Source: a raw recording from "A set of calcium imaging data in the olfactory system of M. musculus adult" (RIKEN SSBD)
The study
In vivo two-photon GCaMP imaging (Olympus FV1000) of the adult mouse olfactory system, covering sensory neuron cell bodies, their axon terminals in glomeruli, and mitral/tufted cell dendrites and cell bodies. The collection compares activity during nasal airflow and during odors at several dilutions.

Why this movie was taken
It is one trial (trial 2, field anterior3, airflow rate 200, probably mL/min) of a series that also includes rates 50, 100 and 300 in the same field. It films mitral/tufted cell dendrites in olfactory bulb glomeruli; the GCaMP variant is not recorded. Both panels show the same 509 x 509 µm field (1.99 µm per pixel). Left: gray fluorescence, fixed contrast, lightly smoothed. Right: dF/F against the 0-9 s mean, 4 µm blur: black no change, red +30%, yellow +80%, white +150% or more, blue -25%, cyan -50%. There are 104 frames, 0.429 s apart, 0.0 to 44.2 s, as a 3-frame running mean. Airflow times are not recorded; an onset near 13 s is only inferred from sampled trials of the series. There is no motion or bleaching correction, and detector offset is not subtracted. Single sniffs cannot be resolved; fast flicker or banding may be aliasing. The trial was not chosen for its content and may be uneventful.

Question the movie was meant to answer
Does calcium signal in mitral/tufted dendrites change during nasal airflow, and if so where, when and in which direction?

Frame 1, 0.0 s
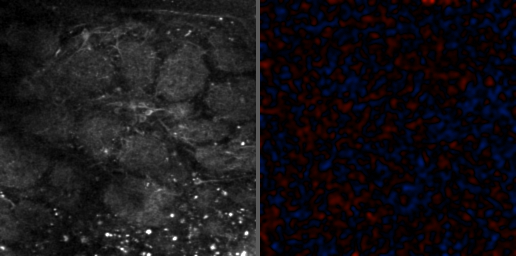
Mitral and tufted cells, the output neurons of the olfactory bulb, are close to rest here, their apical dendrites filling the glomeruli with an even, dim GCaMP signal. Each rounded patch of neuropil, many roughly 80-120 µm across, is probably one glomerulus. Sensory axons expressing the same odorant receptor converge there and release glutamate onto the tufts of its own mitral/tufted cells. The dark seams between them probably hold unlabelled periglomerular cells, glia and vessels. The brighter threads running between glomeruli are labelled neurites, while the intense puncta crowded along one margin could be labelled processes or autofluorescent granules.

GCaMP reports dendritic calcium, which rises with synaptic input and spikes. A fall would mean less ongoing activity, for example when periglomerular and short-axon cells inhibit the tufts or the sensory terminals. The experiment asks what airflow alone does: in other work many olfactory sensory neurons respond to mechanical pressure as well as odor, so air could drive some glomeruli and suppress others.

For now no glomerulus stands out from its baseline: the dF/F fluctuations are weak, of both signs, and form small fragments that cross glomerular borders, as expected of detector noise. Resting does not mean silent, since steady breathing-driven firing would be absorbed into the baseline.

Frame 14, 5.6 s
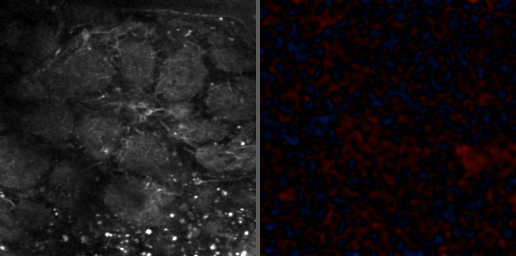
Before the presumed airflow onset, the mitral/tufted population stays near rest, but one glomerulus may have just become active. At 5.6 s, dendritic calcium is slightly raised, by about 4-6%, in the streaky glomerulus at the tissue edge just above the puncta-rich zone. The rise fills much of that neuropil and was absent at 4.7 s, so it fits a shared signal in sister tufts better than the border-crossing noise of the first frame.

A brief burst would explain it: sister mitral/tufted cells share receptor input and, in other work, are coupled through gap junctions and glutamate spillover, which favours synchronous firing. The trigger could be a breath or spontaneous activity. Sideways tissue movement is unlikely, because the bright neurites here stay in place to within about 0.1 µm, but a focus change remains possible, and a weaker rise extends beyond this glomerulus.

Other glomeruli show only faint, short-lived deviations of 1-3%, with no sustained change. A single late rise is provisional; airflow responses must exceed this resting variability.

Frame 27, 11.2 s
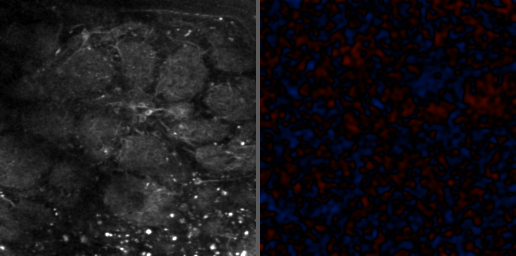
The mitral/tufted population is still near rest before the presumed airflow onset, and its weak activity seems to move between glomeruli. In the streaky glomerulus, the calcium rise was still about 3-4% at 6.4 s, fading by 7.3 s and gone by 7.7 s. A transient of about 2 s fits a short burst followed by calcium clearance and GCaMP decay, though the frame averaging stretches it. Its return to baseline argues against a lasting focus change, but not a brief one.

From 10.3 to 11.2 s, two glomeruli brighten weakly: the next one up along the same edge, by about 3-4%, and the small glomerulus beside the central neurites, by about 4-5%. The large oval glomerulus next to them dips by about 2%. Periglomerular or short-axon cells could suppress one glomerulus while its neighbours are excited, but paired opposite changes this small could also come from a slight focus shift. The faint field-wide dip of about 1% at 8.6 s crosses glomerular borders, so it is probably not inhibition of particular glomeruli.

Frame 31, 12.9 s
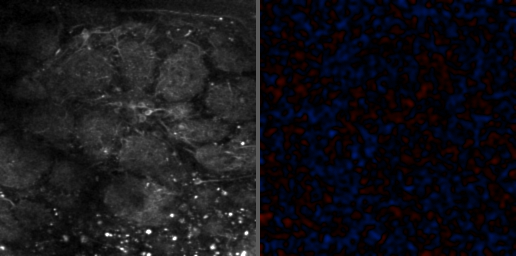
The mitral/tufted population is back near rest just before the presumed airflow onset, and no glomerulus has started a sustained response. The weak calcium rise in the edge glomerulus had largely faded by 11.6 s, leaving a small remnant until 12.4 s. The large oval glomerulus lost its dip over the same period and was slightly above baseline in places by 12.4-12.9 s. Release from local inhibition could explain that reversal, but so could a small drift in focus.

The round glomerulus on the far side of the narrow one shows a faint patchy rise until 12.0 s, then falls to or slightly below baseline by 12.9 s. In the glomerulus near the centre, the upper neuropil rises while its punctate lower border dips. Opposite changes within one glomerulus fit slight tissue movement better than shared input to sister tufts, so my earlier idea of activity moving between glomeruli remains weakly supported.

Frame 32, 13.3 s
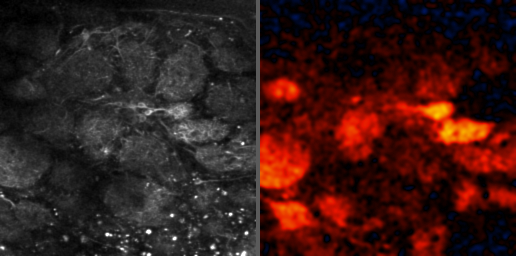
The mitral/tufted population has switched abruptly from rest to a strong response. Within one frame step, calcium rises by about 20-55% on average across a subset of glomeruli. It is strongest in the small glomerulus beside the bright central neurites and its elongated neighbour, at just over 50%, followed by several toward the opposite edge and the central one at about 30-40%. The large oval glomerulus rises only about 10%, and the round one and the edge glomerulus beside the oval are still silent.

Each active patch fills its glomerulus and largely stops at its border, as expected when sister tufts share excitation from one receptor type. Same-sign rises in separate glomeruli make tissue movement an unlikely cause and far exceed the earlier fluctuations. Calcium also rises along a neurite leading into the small glomerulus, probably a dendrite carrying spikes or synaptic depolarization.

The timing fits the inferred airflow onset; mechanosensitive sensory neurons could provide the drive, though trace odor is possible. No glomerulus is clearly suppressed. The apparent selectivity is only partly trustworthy: the scan probably reads the side with the round and oval glomeruli earlier in each frame, so it may have passed them before the onset. The silence of the edge glomerulus beside the oval is better evidence, since tufts read at nearly the same moment are already active.

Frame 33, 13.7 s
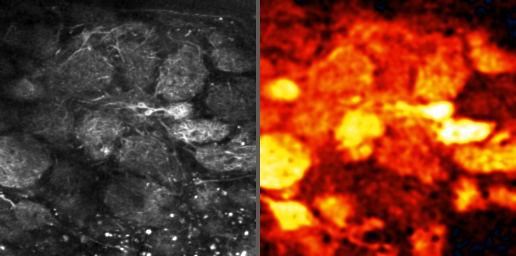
The airflow-time response is both growing and recruiting more of the mitral/tufted population. The strongest responders at 13.3 s still lead: the small glomerulus beside the central neurites and its elongated neighbour average about +125-130% and reach about +150% in places, and the other early responders reach about +85-95%. The large oval glomerulus and the round one across from it now rise about 45-50%. Much of their apparent lag is probably scan timing, because that side of the field is read earlier in each frame. The round one also trailed the oval beside it, read at almost the same moment, so a slower drive or early inhibition may add a real delay there.

Calcium also climbs along the thread leading into the small glomerulus and in a neurite curving around the round one, which fits dendritic depolarization or spikes. The glomerulus at the edge beside the large oval one and the broad one near the puncta stay weak, at about 15%, without falling below baseline, so response strength differs between glomeruli. The spread into the seams probably includes out-of-focus neuropil.

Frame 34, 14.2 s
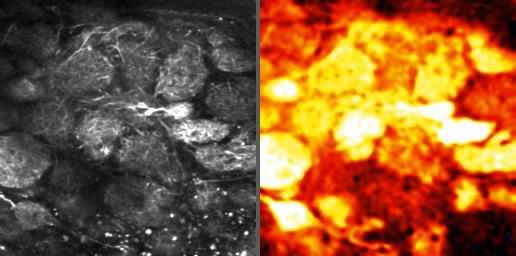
The mitral/tufted population is still being driven more strongly, and the response now reaches nearly every glomerulus to differing degrees. The small glomerulus and its elongated neighbour pass +150% throughout most of their tufts, as do parts of the central one, so any further rise there is hidden. The large glomerulus at the opposite edge reaches about +130%. The large oval and round glomeruli roughly double, to about +85-90%. The edge glomerulus beside the oval, weak until now, reaches about 40%, and its darker rim suggests that its own tufts are active rather than stray light from neighbours.

Continued sensory input, probably amplified by external tufted cells and glutamate spillover, could sustain the climb, although calcium accumulation, GCaMP kinetics and frame averaging also stretch it. Selectivity therefore now looks graded rather than all-or-none. The broad glomerulus near the puncta remains weak, and the puncta-rich corner stays near baseline, which argues against a field-wide brightness artifact. No glomerulus is suppressed below baseline.

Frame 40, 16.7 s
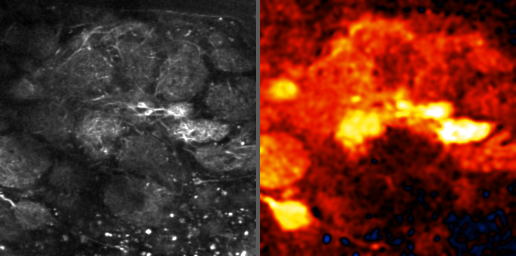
The mitral/tufted response peaked near 14.6 s and is now decaying, at different rates in different glomeruli. The glomerulus just below the central one and the edge glomerulus beside the large oval both peaked near 60%, but by 16.7 s the first is close to baseline at about 7% while the second still holds about 24%. Clearance of calcium at one common rate would not produce that difference, so synaptic drive or inhibition probably differs between them.

The small central glomerulus and its elongated neighbour still average about +120-130% and reach +150% in places, and the central glomerulus holds nearly +90%, whereas the oval and round ones drop to about 25-40%. The large glomerulus at the opposite edge falls from about +135% to about 47%, while the small one next to it, entered by a bright neurite, still holds about +100%, so a strong peak does not guarantee persistence.

Sensory adaptation, transmitter depletion and periglomerular inhibition could all curtail the drive, but the airflow's end is unrecorded. Slight negative values among the puncta do not follow glomeruli and are not convincing inhibition.

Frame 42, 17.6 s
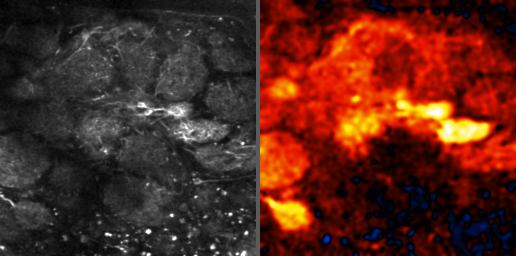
The mitral/tufted response keeps decaying in most glomeruli, but the decline is starting to level off, and the differences between glomeruli are widening. The central glomerulus falls from about 90% to 60%, fading most at its margins, and the small isolated glomerulus near the opposite edge drops similarly, from about 77% to 58%. The elongated glomerulus loses proportionally less, from about 130% to 105%. Its small neighbour dips to about 106% at 17.2 s and then recovers slightly, to about 113%, and the round, large oval and streaky glomeruli stop falling in that step. Passive calcium clearance cannot produce a rise, so sensory drive is still reaching at least the small glomerulus, although saturation at the display ceiling hides how much these tufts have lost.

The broad glomerulus near the puncta had returned close to baseline, and by 17.2-17.6 s small patches within its neuropil dip slightly below it. Periglomerular or short-axon inhibition of its resting activity could begin this way. However, the dips are weak, cover only part of the glomerulus and merge with similar ones among the puncta, so bleaching or a small focus shift remains as likely. Suppression would need to fill the glomerulus and last.

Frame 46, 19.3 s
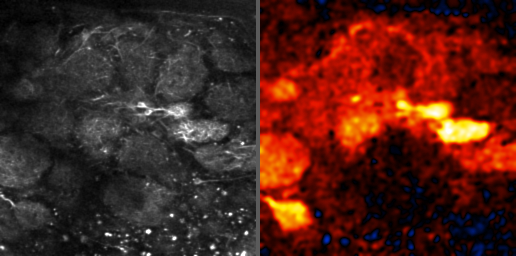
Mitral/tufted activity rebounds and then falls again, so sensory drive is fluctuating rather than simply fading. From 17.6 to 18.5 s the small glomerulus beside the central neurites climbs from about 113% to 127%, the large one at the opposite edge from about 41% to 49%, the streaky one from 29% to 38% and the round one from 37% to about 40%, all well beyond the resting variation of 1-2%. By 19.3 s the small glomerulus is back near 105% and the round one near 23%. Passive clearance cannot produce a rise, so renewed input must be reaching these tufts, and a similar hump at 17.6-18.9 s in three repeat trials at this rate shows that its timing is tied to the stimulus.

Rhythmic drive from breathing or pulsed air is the likely source. However, tufts read later in the scan rebound later, such as the small edge glomerulus entered by a bright neurite, so a fast rhythm is probably being sampled too slowly to give its true period.

The elongated glomerulus stays flat near +100%. The edge glomerulus beside the large oval sinks to about 11%, while in the broad glomerulus near the puncta the dips become smaller and more scattered, which weakens the case for inhibition there.

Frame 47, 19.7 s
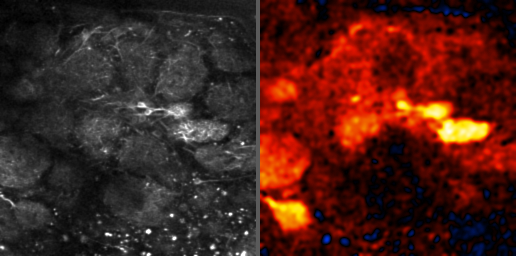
Mitral/tufted calcium is falling again after the rebound, and the response is narrowing to a few persistent glomeruli. The streaky glomerulus slips from about 33% to 21%, while the small glomerulus beside the central neurites drops from about 105% to 92% and its hottest core shrinks. Its elongated neighbour changes less, from about 103% to 97%. The rebound was therefore a brief fluctuation on a declining response, not a return to the first level of activity.

At the opposite edge, the small glomerulus entered by a bright neurite also holds about +70%, well above the large glomerulus next to it at about 36%. Slow decay is thus found in separate places and differs between neighbours, which suggests glomerulus-specific drive or inhibition, although differences in calcium load and clearance could contribute.

A dip of about 25 µm in the quiet glomerulus below the central one grows slightly, but covers too little of its neuropil to indicate suppression of the whole glomerulus, whose average is still a few percent above baseline.

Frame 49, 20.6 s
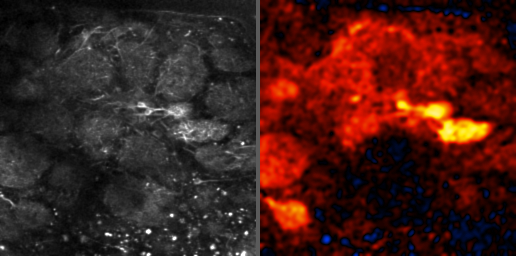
Mitral/tufted activity appears to fall out of step: the central, elongated and opposite-edge glomeruli lose calcium while the round, narrow and large oval ones gain a few percent. The central one drops from about 43% to 28%, the elongated one from about 97% to 75%, and the small glomerulus at the opposite edge from about 70% to 47%. Meanwhile the large oval creeps from about 17% to 20%, the narrow from 10% to 14% and the round one to about 25%.

This is probably not a hand-over between groups of glomeruli. The rises and falls meet along a straight line across the field rather than at glomerular borders, as expected when a rhythmic, breath- or pulse-linked drive is read line by line by a slow scan. The rhythm itself is real, because it is largest in the most active tufts and hardly touches the puncta, but its true order and period cannot be read here. Sideways drift stays constant over this interval, so movement does not explain it.

In the quiet glomerulus below the central one, the dip spreads into several patches over two successive frames. However, its average stays at baseline and similar fragments continue into the broad glomerulus and the puncta, so local inhibition is not established.

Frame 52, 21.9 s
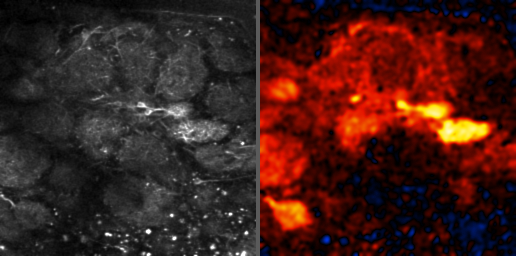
Mitral/tufted activity rebounds a second time. From 20.6 to 21.9 s the elongated glomerulus climbs from about 75% to 87%, the central one from about 28% to 36%, and the small glomerulus at the opposite edge from about 45% to 54%, while the small glomerulus beside the central neurites holds near 85%. The round, narrow and large oval glomeruli slip by a few percent, and the neighbours at the edge beside the oval sink closer to baseline.

Passive calcium clearance cannot produce a rise, so sensory drive is still reaching these tufts. Three repeat trials at this rate show a similar rebound near 21-22 s, which ties the fluctuation to the stimulus or to breathing reset by it. The opposite changes on the two sides of the central neurites again divide along the scan lines, so they reflect when each side was read rather than activity passing between glomeruli. A tilt or focus shift is unlikely, because position stays steady and the changes scale with activity.

In the quiet glomerulus below the central one, the dips shrink to a few specks, which weakens the local inhibition I considered at 20.6 s. The remaining dips, in the broad glomerulus and among the puncta, still do not follow glomerular borders.

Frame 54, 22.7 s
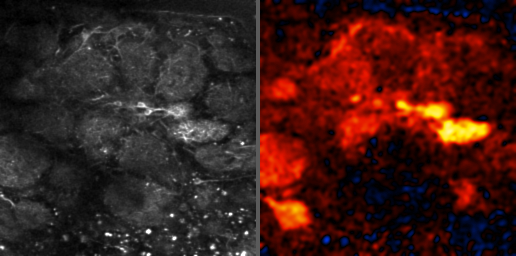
Mitral/tufted calcium resumes its decline in most responding glomeruli, including the persistent ones. The elongated leader slips from about 87% to 77% and its small neighbour from about 85% to 75%. The central glomerulus gives back its small recovery, falling to about 29%, and the small isolated glomerulus toward the opposite edge drops from about 44% to 31%. The streaky glomerulus fades to about 11%. Glomeruli on both sides of the central neurites now fade together, as the second rebound passes.

The elongated glomerulus and the streaky one beside it are close neighbours but still differ about sevenfold, which fits lasting input to particular tufts, although a large calcium load clearing slowly remains possible.

Near the puncta, a patch about 40-50 µm across strengthens to about 20-25% on average, and about 35% at its core, by 22.7 s. The same patch rose by about 95% near 14.6 s, so it is probably a small tuft of its own that is briefly re-excited. The surrounding puncta do not brighten with it and sideways drift is steady, so a focus shift is less likely.

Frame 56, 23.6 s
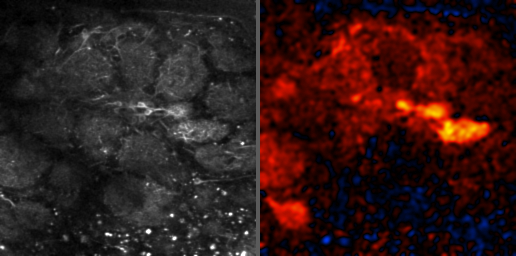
Mitral/tufted calcium now falls faster, and the persistent glomeruli join the decline. Most of the loss comes after 23.2 s: the elongated leader drops from about 69% to 50%, the small edge glomerulus entered by a bright neurite falls from about 45% to 28%, and the central one goes from about 22% to 13%. Passive clearance normally slows as calcium falls, so an abrupt loss after a slow decline suggests that sensory drive had been sustaining the leader and has weakened. The airflow has probably ended, about 10 s after the inferred onset: its timing is unrecorded, but the same tufts fall within the same frames in three repeat trials at this rate, as a timed stimulus would produce.

The round and large oval glomeruli lose little, but that side of the field is read earlier in each frame and would show a shared end slightly late. Dips spread along the side of the broad glomerulus and across its borders, so a slight focus or brightness change could contribute there, and they do not show glomerular inhibition.

The patch near the puncta fades to about 5% by 23.6 s, so its late rise was transient rather than sustained excitation.

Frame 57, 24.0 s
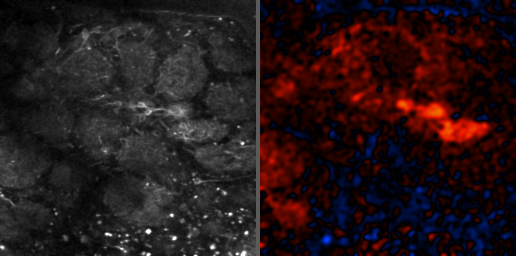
Mitral/tufted activity is now collapsing across the population, including the glomeruli that had persisted longest. In a single frame step the elongated leader loses almost half its remaining signal, from about 50% to 28%. Its small neighbour falls from about 50% to 35%, and the neurite leading into it dims with it. The small edge glomerulus drops to about 14%, and the round and large oval glomeruli, which lost little by 23.6 s, now fade to about 8-9%.

This shared timing after uneven decay strengthens the idea that a common sensory drive has ended, probably because airflow stopped, leaving calcium extrusion and GCaMP decay to set the fall. The leader loses far more than quiet areas, so a field-wide dimming can explain only part of it.

Dips also enlarge in the quiet glomerulus below the central one. Suppression after the stimulus is possible, but they remain patchy and cross glomerular borders, so dimming or drift is at least as likely.

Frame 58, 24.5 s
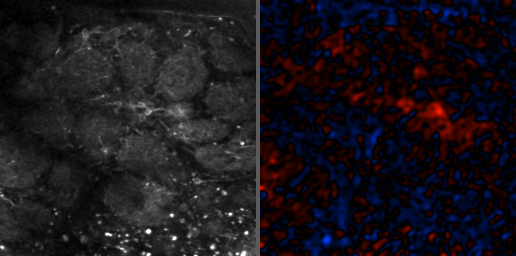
The mitral/tufted population is almost back to rest, and the elongated leader collapses fastest. In one frame step its calcium falls from about 28% to 8%. The small glomerulus beside it averages about 15-18% with a core near 25%, so it is now the strongest remaining response, and the neurite leading into it fades too. The round and large oval glomeruli break up into weak fragments of both signs, while the large glomerulus at the opposite edge keeps only faint patches of about 4%.

The leader fell from about 70% to 8% in 1.3 s, which shows that its calcium and GCaMP signal can clear quickly, so the slow clearance I offered for its long persistence now looks unlikely; continuing sensory drive explains it better. Loss of that drive, probably at airflow end, could be sharpened by periglomerular inhibition.

Dips spread through the central glomerulus, by about 2%, and the quiet one below it, but also across seams and along the tissue margin, so at this moment they cannot be separated from slight field-wide dimming or a focus shift.

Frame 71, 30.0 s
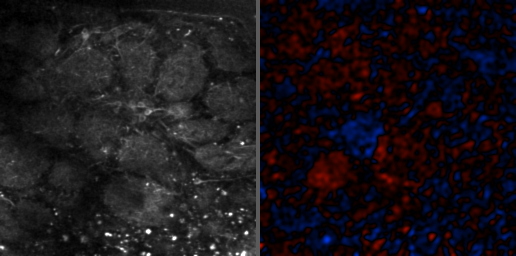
Mitral/tufted activity settles into opposite after-states once the airflow-time response ends: the central glomerulus goes below baseline while two of its neighbours rise weakly. By 25.3 s the elongated leader is at baseline, and by 27.5 s the small glomerulus beside the neurites has lost its last core.

The central glomerulus, earlier near +150%, is 5% low by 24.9 s, about 7% low by 26.2 s and stays there to 30.0 s. Nearly all of its neuropil is below baseline while the rest of the field is within about 1%, which meets my test for suppression and outweighs the dimming or drift I could not exclude at 24.5 s. The dip recurs at 2-8% in three repeat trials at this rate and is deeper, about 12%, in one at the higher rate 300, so local drift is an unlikely cause. Sensory adaptation, periglomerular inhibition or afterhyperpolarization could cut its resting activity, though bleaching after strong excitation is not fully excluded.

A dim glomerulus between the large opposite-edge one and the broad one rises from about 25.3 s, wavers, reaches about 10-12% at 28.3-29.6 s, then slips slightly. The formerly quiet glomerulus below the central one rises by about 4-5% from 28.3 s. Rebound or renewed breath-driven input could explain these confined rises, which field-wide brightening would not.

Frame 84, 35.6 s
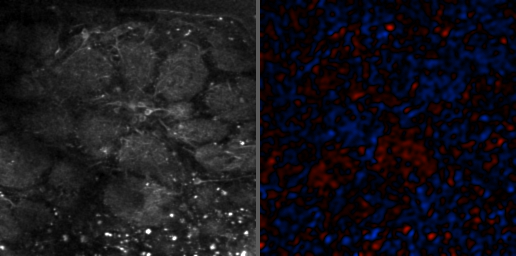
Well after the airflow-time response, individual glomeruli still change activity at different times. The once-quiet glomerulus below the central one takes over as the most active: its calcium stays patchy at 4-6% until 31.8 s, fills its tuft at about 8-11% by 32.2-33.1 s, then fades and is still about 4% up at 35.6 s. The dim glomerulus between the large opposite-edge one and the broad one drops to about 5% by 30.9 s and lingers there. In three repeat trials at this rate the same two glomeruli rise in the same order, the dim one near 27-30 s and the other near 31-35 s. That makes purely spontaneous activity unlikely; each glomerulus probably has its own delayed after-effect of the stimulus, such as release from inhibition or recovery of breath-driven input.

The central glomerulus stays below baseline, but its dip becomes shallower, from about 6-7% to 4%. It began well before its neighbour's rise and weakens as that rise peaks, so inhibition from this neighbour probably did not cause it. Partial recovery from adaptation or local inhibition fits, while bleaching alone would not reverse.

By 35.6 s, the large oval glomerulus and nearby tissue also dip, by about 3-4%. These dips cross glomerular borders, so drift or bleaching is likelier there than suppression.

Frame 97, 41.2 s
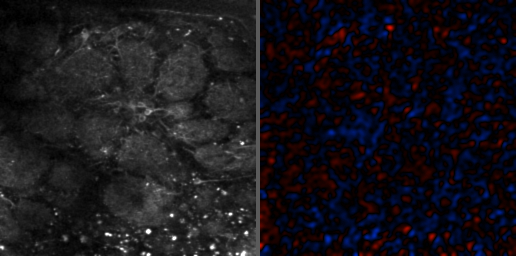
Mitral/tufted activity settles close to its pre-airflow level, with no new glomerular response. The glomerulus below the central one loses most of its remaining calcium rise by 36.5 s and is near baseline from about 37 s, apart from faint patches. Its late activity was therefore a bout lasting several seconds, not a lasting gain in excitability. The dim glomerulus between the large opposite-edge one and the broad one keeps a weak, fragmentary rise of 1-3%.

The central glomerulus stays 4-6% below baseline throughout, so the recovery I inferred at 35.6 s has stopped short. The rest of the field is down by only about 1%, and sideways displacement has stayed within about 0.1 µm since 26 s, so neither general dimming nor fresh movement explains a dip confined to this tuft. Lasting inhibition or adapted sensory drive could hold resting activity down, though bleaching of a strongly excited tuft remains possible some 17 s after the response collapsed. Flanking rises and dips along the central neurites do show a small, fixed displacement.

The large oval glomerulus's dip also weakens, reappears at 40.3-40.8 s and is mostly gone soon after, often extending past its border, so sustained suppression there is unlikely.

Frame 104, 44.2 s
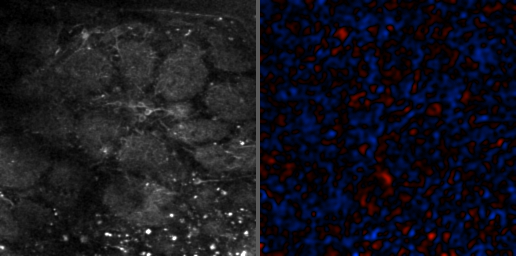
The mitral/tufted population ends the trial near rest, with no second glomerular response. The weak rise in the dim glomerulus between the large opposite-edge one and the broad one is gone by about 43.4 s, so its late activity has ended too.

The one new local event lies on the rim of the broad glomerulus, facing the glomerulus below the central one. From 42.9 s a strip roughly 30 µm long strengthens to about 20% at its brightest and persists to 44.2 s. A few labelled dendrites or a tufted cell at the border could be active, but the glomerulus as a whole is not recruited, and a slight shift of its bright edge into the dark seam would look similar.

Weak dips of about 1-5% meanwhile appear in many glomeruli and seams, which favours slight dimming or a focus change over inhibition for these late changes. The central glomerulus is still about 4% low, no longer much deeper than some others, so this moment alone would not show suppression; the case rests on its early start and on its return after airflow in repeat trials. The clear answer remains a graded, reversible excitation from about 13 to 25 s.

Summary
Mitral and tufted cells send apical dendrites into glomeruli, where sensory axons sharing one odorant receptor excite them and local interneurons limit their output. GCaMP reports the resulting dendritic calcium. Until 12.9 s the tufts stayed near rest, with only brief fluctuations of a few percent. At 13.3 s calcium rose abruptly, most strongly in the small glomerulus beside the central neurites and its elongated neighbour. By 14.2 s nearly every glomerulus had joined to differing degrees, and the response peaked near 14.6 s.

Decay then differed between glomeruli. Some neared baseline by 16.7 s, while the elongated one stayed near +100% until 19.7 s and at about 70-90% until 23.2 s. Two rebounds, near 18.5 and 21.9 s, show that sensory drive fluctuated during this period. The elongated glomerulus collapsed to about 8% by 24.5 s and reached baseline by 25.3 s, probably because a shared drive ended. Afterwards the central glomerulus stayed about 4-8% below baseline while two neighbours rose weakly, by about 10% each, at different times. By 44.2 s the population was near rest.

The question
The movie answers this partly. Dendritic calcium clearly changes, and the direction is up: it rises between 12.9 and 13.3 s, is widespread and graded at 13.7-14.2 s, persists selectively at 19.7 s and collapses at 23.6-24.5 s. The rise is strongest in the small and elongated glomeruli, the central one and several at the opposite edge; the broad glomerulus near the puncta responds weakly. No glomerulus is convincingly suppressed during the response. Which glomerulus starts first is mostly unresolved, because the slow scan reads one side of the field earlier in each frame.

Airflow as the cause is only inferred, because its times are unrecorded, and trace odor or a change in breathing cannot be excluded. Three repeat trials at this rate start and collapse in the same frames, about 10 s apart, as expected of a timed stimulus. The central glomerulus's dip after 24.5 s also recurs in them and is deeper in one trial at rate 300, which favours real after-suppression, although bleaching of a strongly excited tuft is not excluded.

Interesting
1. Strong responders separate later: the large glomerulus at the opposite edge decays early, whereas the elongated one persists. Receptor-specific adaptation or local inhibition could cause this. I am confident of the difference, not of the mechanism. Imaging sensory terminals and tufts together, with GABA receptors blocked, would separate the two.

2. A compact, cell-like body among the central neurites stays active with the small glomerulus at 19.7 and 24.0 s. It may be an external tufted cell whose dendrite enters that tuft. I am moderately sure of the shared activity and less sure of the identity. A z-stack with single-cell filling or photoactivated tracing would test it.

3. Long after the main response, a dim glomerulus rises to about 12% near 29 s and the one below the central glomerulus to about 11% near 33 s. Both rises recur in that order in three repeat trials, so they are probably delayed after-effects of the stimulus rather than spontaneous activity. I am moderately confident of the timing and not of the cause; recording respiration and airflow, and blocking GABA receptors, would test release from inhibition.

4. The rebounds near 18.5 and 21.9 s also recur across trials. Breathing or pulsed air sampled too slowly is the likely source, since the bands slant along the scan. I am confident that drive fluctuates but not of its period; faster line scans with recorded airflow would give it.

